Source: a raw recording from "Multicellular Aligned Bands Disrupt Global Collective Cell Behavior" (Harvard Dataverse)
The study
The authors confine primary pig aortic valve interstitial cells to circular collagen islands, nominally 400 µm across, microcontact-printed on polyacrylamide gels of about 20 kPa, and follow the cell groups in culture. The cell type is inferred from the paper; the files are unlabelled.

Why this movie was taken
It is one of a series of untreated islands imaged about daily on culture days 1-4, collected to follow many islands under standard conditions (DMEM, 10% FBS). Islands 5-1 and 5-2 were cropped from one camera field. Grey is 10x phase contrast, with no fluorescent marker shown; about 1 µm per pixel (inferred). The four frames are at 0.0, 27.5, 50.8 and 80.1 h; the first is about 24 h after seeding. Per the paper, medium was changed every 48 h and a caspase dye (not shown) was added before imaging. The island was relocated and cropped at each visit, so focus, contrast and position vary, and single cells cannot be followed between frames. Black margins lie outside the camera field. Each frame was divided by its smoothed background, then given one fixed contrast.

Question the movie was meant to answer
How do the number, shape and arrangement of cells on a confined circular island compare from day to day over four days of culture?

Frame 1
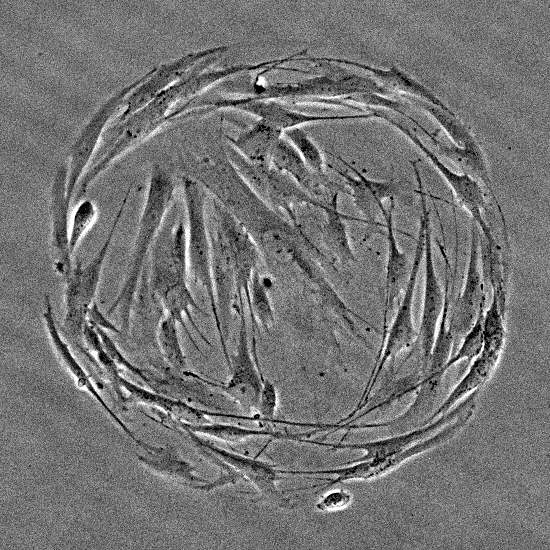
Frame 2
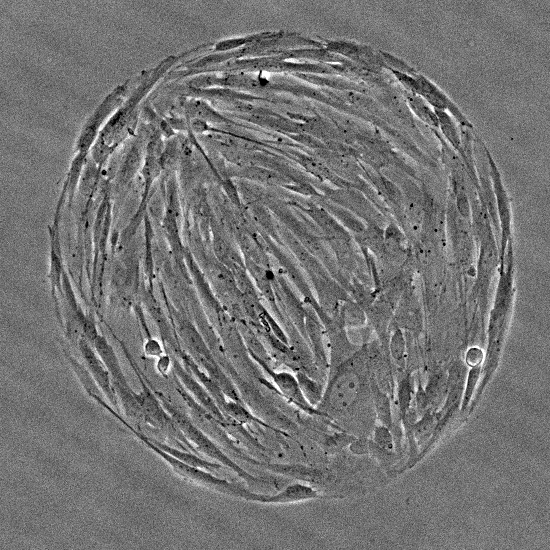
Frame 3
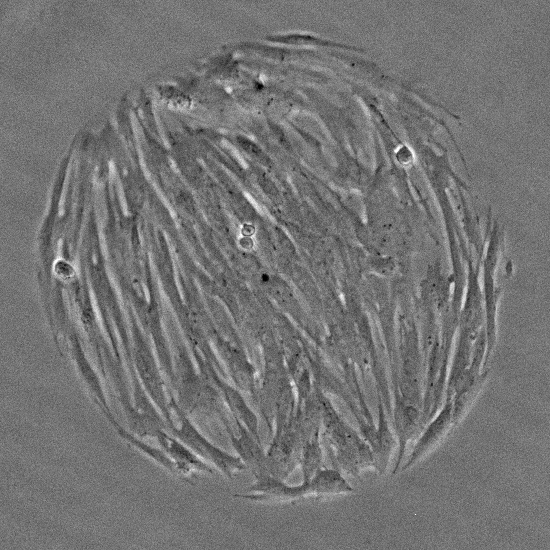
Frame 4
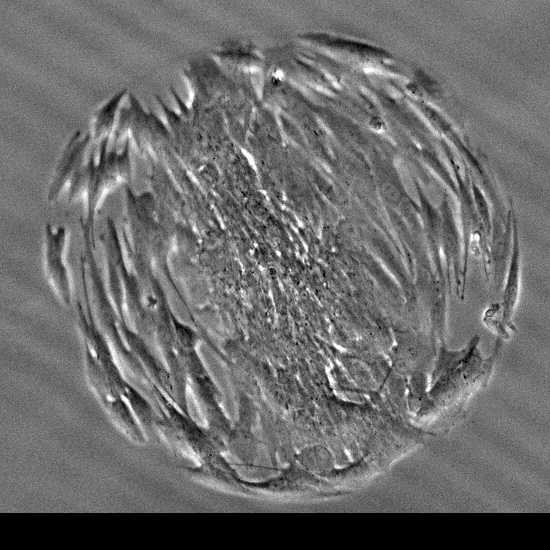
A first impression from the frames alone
An uncovered patch under the rim at 0 h marks the later fan apex and notch. At 0 h a cell bundle arches along the upper-left rim over a smooth, apparently empty patch, and interior cell tips point up to that patch without crossing it. At 27.5 h the fan of streams converges there. At 50.8 h the tangential rim cells over it are no longer evident, and by 80.1 h the notch is there. The failure site may therefore be set on the first day: either by weak collagen that cells bridge and never grip well, or by the initial gap forcing the streams into a misfit that later concentrates tension. The earlier notes link apex to notch but not to this 0 h gap. Location is read by eye relative to the rim and the fixed specks; the mechanism is inference.

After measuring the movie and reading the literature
Day-one cell fan, not bare patch, foreshadows notch
On one round island of heart-valve cells, the rim spot that was notched on day 4 was already where cells fanned together on day 1; the bare patch there is one of several, and the largest led to no notch, so a gap by itself is a poor predictor.

Tests that failed or could not be run come first. The first reader proposed that a bare patch under the rim on day 1 sets the day-4 tear. Patch and notch do not overlap: 0 of 9 traced notch points fall in the patch in 4 of 4 registrations; the notch is on rim that cells covered on day 1. In the same island a bare pocket twice as large, at 54 deg, gave no fan or notch, and it leads the open-area profile at 12 of 12 settings. Day-1 gaps are distinctive at the notch in 0 of 2 notched islands. Collagen and traction were not imaged, so cause is untested.

What is seen: the patch exists and has the texture of bare gel, and it shares the notch's angle after registration on two fixed specks. What marks that angle is cell orientation. Inner cells converge there in frame 1, and the fan stays at 115-130 deg to frame 4. A winding test, which recovers defects in a synthetic disc, finds a +1/2 defect inside the patch on day 1 (0.63-0.65 R), then at 0.79-0.83 R on day 2, then none inside 0.9 R on that side. In 9-1 a defect at 0.61-0.66 R, 103 deg, on day 2 is likewise gone by day 3, and the notch opens near 92 deg. Day-3 fan apex matches the notch in 2 of 2 notched islands.

Evidence against a general rule: the day-1 fan marks the notch in only 1 of 2. In 1-1 the defect also moves outward, to 0.87-0.90 R, with no clear notch. In 4-2 a rim defect precedes torn-looking, flattened rim by eye, but the outline shows no deficit, and day 1 predicts nothing. The second defect of 5-2 is at 0.47-0.51 R, not the 0.669 R of disc theory (PMC8767198).

Could processing produce it? Background division and fixed contrast apply to whole frames and cannot make a one-sided fan that stays in register. Daily cropping and focus changes limit positions to about 10 px and 3 deg; rotation was not checked in the other islands. With four frames, one per day, single cells are not followed, and the defect's shift is between snapshots, not tracked. Some filters or focus could hide the thin lamella.

The likely reading is that the wedge is the unfilled core of the misfit between tangential rim and inner band; that tension then tears the rim is inference. The source paper was not readable; its title concerns aligned bands, and from memory it reports detachment at band ends, so that link is probably its own. The gap idea adds little.

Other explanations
1. Weak or missing collagen at the patch: about 8%. For: bare texture. Against: cells cover the site by 27.5 h; the notch is on the covered rim, not the patch. A print fault under the rim cannot be excluded; needs collagen label, not available.
2. The initial gap creates the misfit: about 12%. For: gap and +1/2 defect coincide in frame 1. Against: the larger 54-deg gap gave neither defect nor fan; gaps are not distinctive at the damage in 9-1 or 4-2. Order is unresolved, since both are present in the first frame.
3. Chance coincidence of one of several gaps with the notch: about 12%. For: ranks of 7-19% (5-2), 29% (9-1), 45% (4-2); one site chosen after the outcome.
4. Registration, crop or processing artefact: under 3% for the angle. Specks and rim fits agree to about 10 px.
5. A thin lamella covers the patch: open; does not change the conclusion.

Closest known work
Nearest opened: PMC8767198, theory that also reports Duclos et al. 2017: spindle cells in a disc hold two +1/2 defects, equilibrium radius 0.669 R. Same: defects in a confined disc; one 5-2 defect at 0.63-0.65 R. Differs: the other is at 0.47-0.51 R, and here defects lie nearer the rim on later days; no voids or tearing there. Left as new: only the day-by-day link from wedge to rim notch, in 2 islands.
PMC13469578 (opened): model in which holes nucleate near +1/2 defects at low friction. Differs: simulated extensile monolayer, interior holes.
PMC13274700 (opened): aligned fibroblast sheets contract along the director and peel from edges. Differs: large PDMS sheets, no site prediction.
PMC8478414 (opened): rat embryonic fibroblasts become radial at circular borders; rigid substrate; no notch in the passages read.
PMC10778193 (opened): same laboratory, spheroids; no relevant passage.
Source paper PMC10334361: not openable; likely closest.

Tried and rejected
First rim outlines failed in frames 2-4 and were replaced; 1-1 is unreliable (debris, other contrast). The notch was traced by hand. My earlier count of 3 of 3 damaged islands is withdrawn: the outline does not show a deficit in 4-2, so it is 2 of 2 clear notches. The claim that all islands have two opposed poles is also withdrawn: day-3 apices are about 170 deg apart in 5-2, 165 in 9-1, but 120 in 4-2 and 130 in 1-1. Fan score at four settings: 120-130 deg in frames 1-3 of 5-2 at all; frame 4 gives 105-120, and 260 at one. Not possible here: blind scoring over all islands, collagen label, traction. Ten searches gave no paper using day-1 gaps to predict tears.

